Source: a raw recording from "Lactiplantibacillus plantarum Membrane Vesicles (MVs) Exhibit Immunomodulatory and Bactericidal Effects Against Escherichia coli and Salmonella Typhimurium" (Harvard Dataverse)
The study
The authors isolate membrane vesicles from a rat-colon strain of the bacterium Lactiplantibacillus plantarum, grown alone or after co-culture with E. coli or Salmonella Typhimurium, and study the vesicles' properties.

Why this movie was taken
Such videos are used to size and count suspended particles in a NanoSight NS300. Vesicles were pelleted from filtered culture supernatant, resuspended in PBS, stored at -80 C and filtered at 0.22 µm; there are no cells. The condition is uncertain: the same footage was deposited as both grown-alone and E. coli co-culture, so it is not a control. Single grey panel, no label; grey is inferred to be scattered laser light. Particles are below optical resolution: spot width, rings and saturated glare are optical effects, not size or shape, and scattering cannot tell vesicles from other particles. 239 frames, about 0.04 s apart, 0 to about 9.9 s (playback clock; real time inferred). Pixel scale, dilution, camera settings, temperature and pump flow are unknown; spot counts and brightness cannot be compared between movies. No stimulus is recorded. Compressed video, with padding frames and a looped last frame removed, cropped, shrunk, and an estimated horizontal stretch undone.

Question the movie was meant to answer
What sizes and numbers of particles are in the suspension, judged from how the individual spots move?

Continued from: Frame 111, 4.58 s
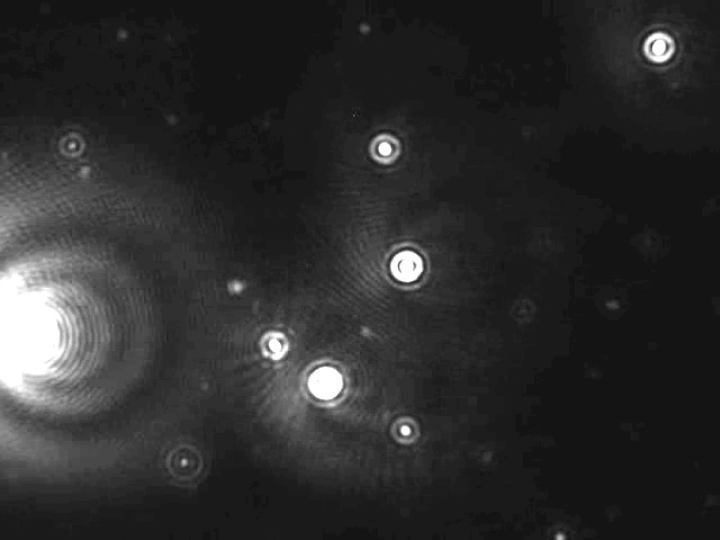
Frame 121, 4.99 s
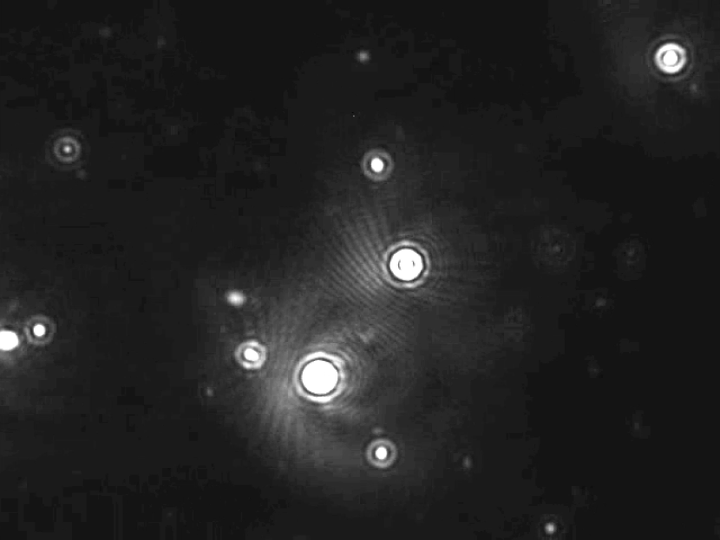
The nanoparticles continue their random walks, and over 0.4 s these blur the slow shared flow. The upper-centre strong scatterer, the lower-right one and the central scatterer's former ringed neighbour end left and lower, whereas the upper-right strong particle goes right and the central core moves slightly up and left. The scatterer between the upper-centre and central ones hardly moves. The average over all particles is still compatible with the earlier left and downward drift, so diffusion alone can explain the exceptions. The lower-right particle again travels far, but bias in its path prevents a size estimate. The central pair's gap widens further, supporting a loose neighbour.

The large left scatterer, now at the edge, stays flared to 4.91 s and is compact by 4.99 s, exposing a ringed particle on its right. That particle was probably hidden, not newly shed; I cannot tell whether it is the earlier left neighbour. The ringed particle below left vanishes by 4.70 s, flashes back at 4.83 s and is absent after the flare collapses, so glare alone cannot explain its losses.

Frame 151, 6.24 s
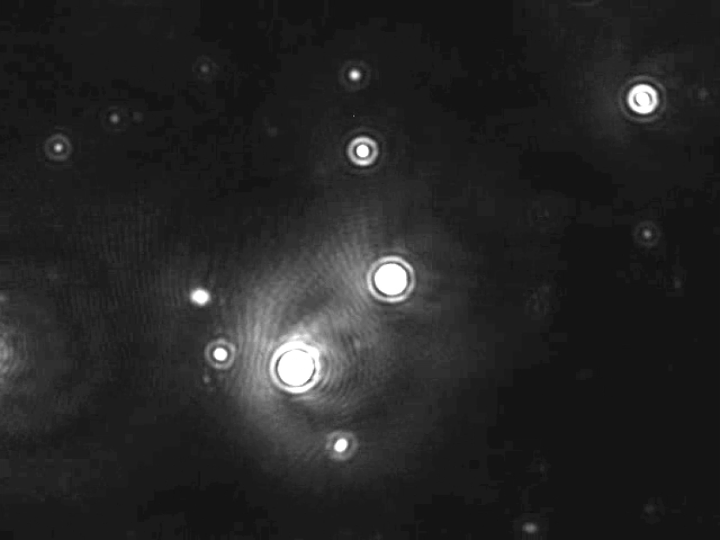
The nanoparticles are being carried left by a slow shared flow while Brownian motion spreads them vertically. Over 1.25 s both remaining strong central scatterers, the former ringed neighbour, the upper-centre and upper-right particles and most weaker ones end farther left, but the upper-right one descends as the upper-centre one rises. A faint particle at far right goes against the flow. The strong particle below centre moves down until 5.41 s, then back up, a random reversal the flow alone would not explain.

The central scatterer and its ringed neighbour travel left together while their gap opens, narrows and partly reopens. I made too much of the steady widening: independent walks in shared flow fit better. A weak point beside the central core at 5.62 s was probably hidden, not budding.

The large left scatterer crosses the edge by 6.24 s, leaving only its rings and halo in view. Faint particles become visible at upper left from 5.82 s, probably by entering focus, so counts change without vesicle production.

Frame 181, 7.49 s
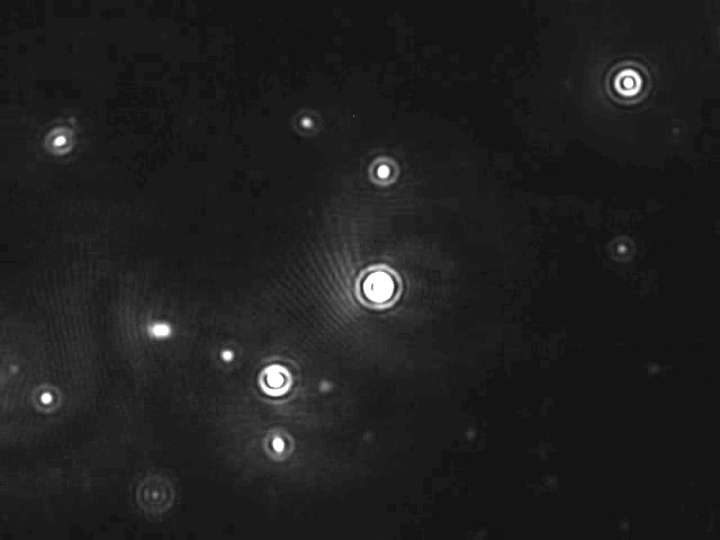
The nanoparticles are still drifting left and down on average, but thermal motion outweighs that drift for some. Both large central scatterers, the upper-right one and the particle below centre end farther left, the last by several times the shift of the large ones. Its steps are larger than theirs but no larger than the upper-centre particle's, so faster flow at its depth probably adds to ordinary diffusion. The upper-centre one ends right and lower, and a particle that crosses the left edge by 6.45 s keeps wandering inward against the flow; the upper-left particle goes right until 6.86 s, then returns, as random walks can.

The bright particle left of centre flares at 6.86 s, almost vanishes at 7.28 s and is bright again one frame later while its path continues, so changing orientation or interference fits better than loss from focus. A weak spot above the lower large core stays where it is at 7.32 s as the core moves down and away, and is gone by 7.49 s. It is probably a separate faint particle that loses visibility, rather than an optical image of the core or a budding vesicle. A broadly ringed particle, probably out of focus, comes and goes at lower left.

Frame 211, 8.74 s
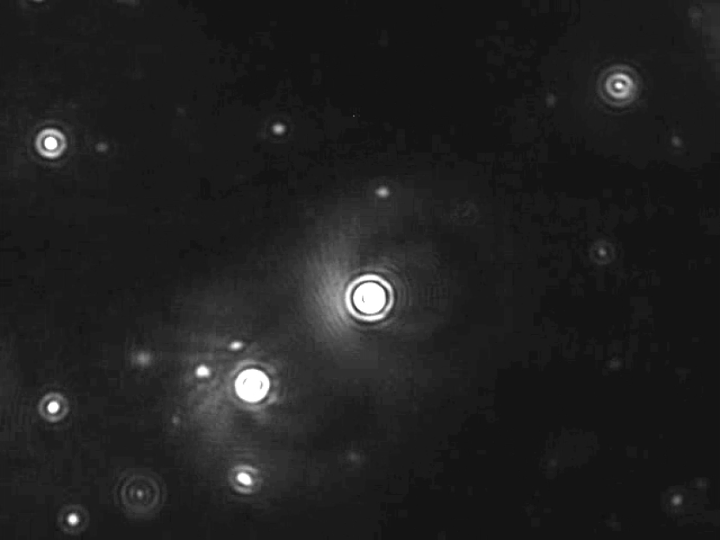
The nanoparticles are still carried slowly left and down while single random walks run against the flow. Both large central scatterers, the upper-left one and several weaker particles shift left until about 8.11 s. The upper-left one, the far-left one and the upper-centre one, now dimmer, then turn back right, and the upper large one follows after 8.32 s, while the lower large one nearly stalls. Averaged over all particles, however, the flow does not reverse, and any slackening is within the random error, so these turns are probably diffusion. Sizing would still need the shared drift subtracted. The particle below centre makes its longest move after 8.53 s, again farther left than its neighbours.

The upper large scatterer's glare collapses at 7.78, 7.90 and 8.11 s and recovers within a few frames each time, as a turning irregular particle could. No spot is exposed beside the compact core, again disfavouring budding. A weak particle right of the lower large one drifts into its glare, which does not show binding. Another appears above that scatterer and brightens from 8.32 s, though absent when the glare was compact at 8.11 s, so it probably diffused into focus rather than being shed.

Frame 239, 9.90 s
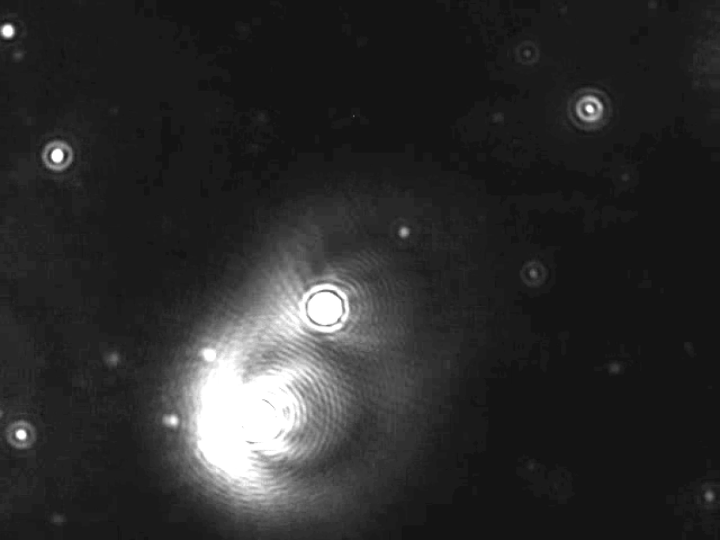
The nanoparticles are still diffusing in a shared flow that runs left and down. Both large scatterers, the far-left one and the upper-right, upper-left and weaker right-hand particles all end lower, and another enters over the top edge. Several of these, including the upper large scatterer, the far-left and the upper-right particles, also end farther left, while the weak one above the upper large scatterer goes right, as diffusion allows.

The two small neighbours of the lower large scatterer were unlikely to be attached: one nearly touches its rings at 9.11 s and then separates, while the other moves independently. The strong particle below climbs toward that scatterer until a huge flare hides it by 9.90 s, which shows neither binding nor fusion.

The upper large scatterer dims by 9.69 s and recovers by 9.90 s, consistent with turning. The upper-centre and lower-left particles fade, probably by leaving focus. Short, interrupted tracks and possible clumps therefore limit size and count estimates, and the motion cannot identify which particles are vesicles.

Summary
The suspension contains nanoparticles recovered from *L. plantarum* culture, probably including vesicles. In other Gram-positive bacteria, membrane escapes through enzyme-cut holes in the peptidoglycan wall (PMC5589764). Here, with no cells, water molecules drive the particles' random walks. By 0.12 s neighbours move separately, and smaller particles should diffuse faster.

A slow shared flow runs left and down from the start to 9.90 s, about 2% of the field per second along each axis. Over a fraction of a second it is hidden by diffusion, and no reversal or lasting change of direction is resolved. Particles enter and leave the viewed volume: a bright one enters by 1.62 s, and the large left scatterer has gone by 6.24 s.

The left scatterer repeatedly flares and collapses, as between 2.25 and 2.29 s, consistent with an irregular clump turning. An upper-left pair crosses without fusing (1.62 to 2.25 s), and the central scatterer's neighbour stands apart by 4.58 s. No vesicle formation, fusion or bursting is demonstrated.

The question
The movie answers this partly. It shows a sparse mixture of unequal mobility. With drift removed, the strong upper-left particle, followed from 0.00 to 4.24 s, diffuses about four times more slowly than the upper-centre one, so its hydrodynamic diameter is probably about four times larger. Brighter particles tend to move less, but with wide exceptions. The lower-right particle's long leftward path by 4.58 s reflects a biased path, probably faster flow at its depth, because its separate steps are ordinary. Roughly twenty points are distinguishable at 0.00 s and again at 9.90 s, but membership changes and glare hides neighbours, as at 1.62 s. Without pixel scale, temperature and viscosity, I cannot give diameters in nanometres; without dilution and sampled volume, I cannot give a concentration. Nor can the movie identify vesicles or show an effect of co-culture.

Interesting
First, very strong scatterers are present although the sample passed a 0.22 µm filter. Vesicles of another *L. plantarum* strain measure 50 to 170 nm, and one strain's are reported to form assemblies of about 800 nm (PMC11725429). Clumping fits only if clumps survived filtration or re-formed; contamination or deformable particles are alternatives. Confidence in an unusual large population is moderate. Compare fresh and stored samples before and after filtration, with PBS blanks and cryo-EM.

Second, the left scatterer's abrupt flares (1.62, 2.25 s) suggest a nonspherical or multi-part object. It flares independently of the central one, so the laser is not the cause. Confidence is moderate, since interference also changes brightness. Faster uncompressed imaging, depolarised scattering and cryo-EM could test this.

Third, scattering predicts mobility only loosely: the upper-left particle is slower than several that saturate more, including the upper-centre one. Particles might differ in refractive index through cargo, or include dense protein aggregates or open, weakly scattering clumps. Confidence is low because focus and beam position also affect brightness. Tracking density-gradient fractions, with membrane-dye labelling, dye-only controls and detergent or protease treatment, could separate these possibilities.

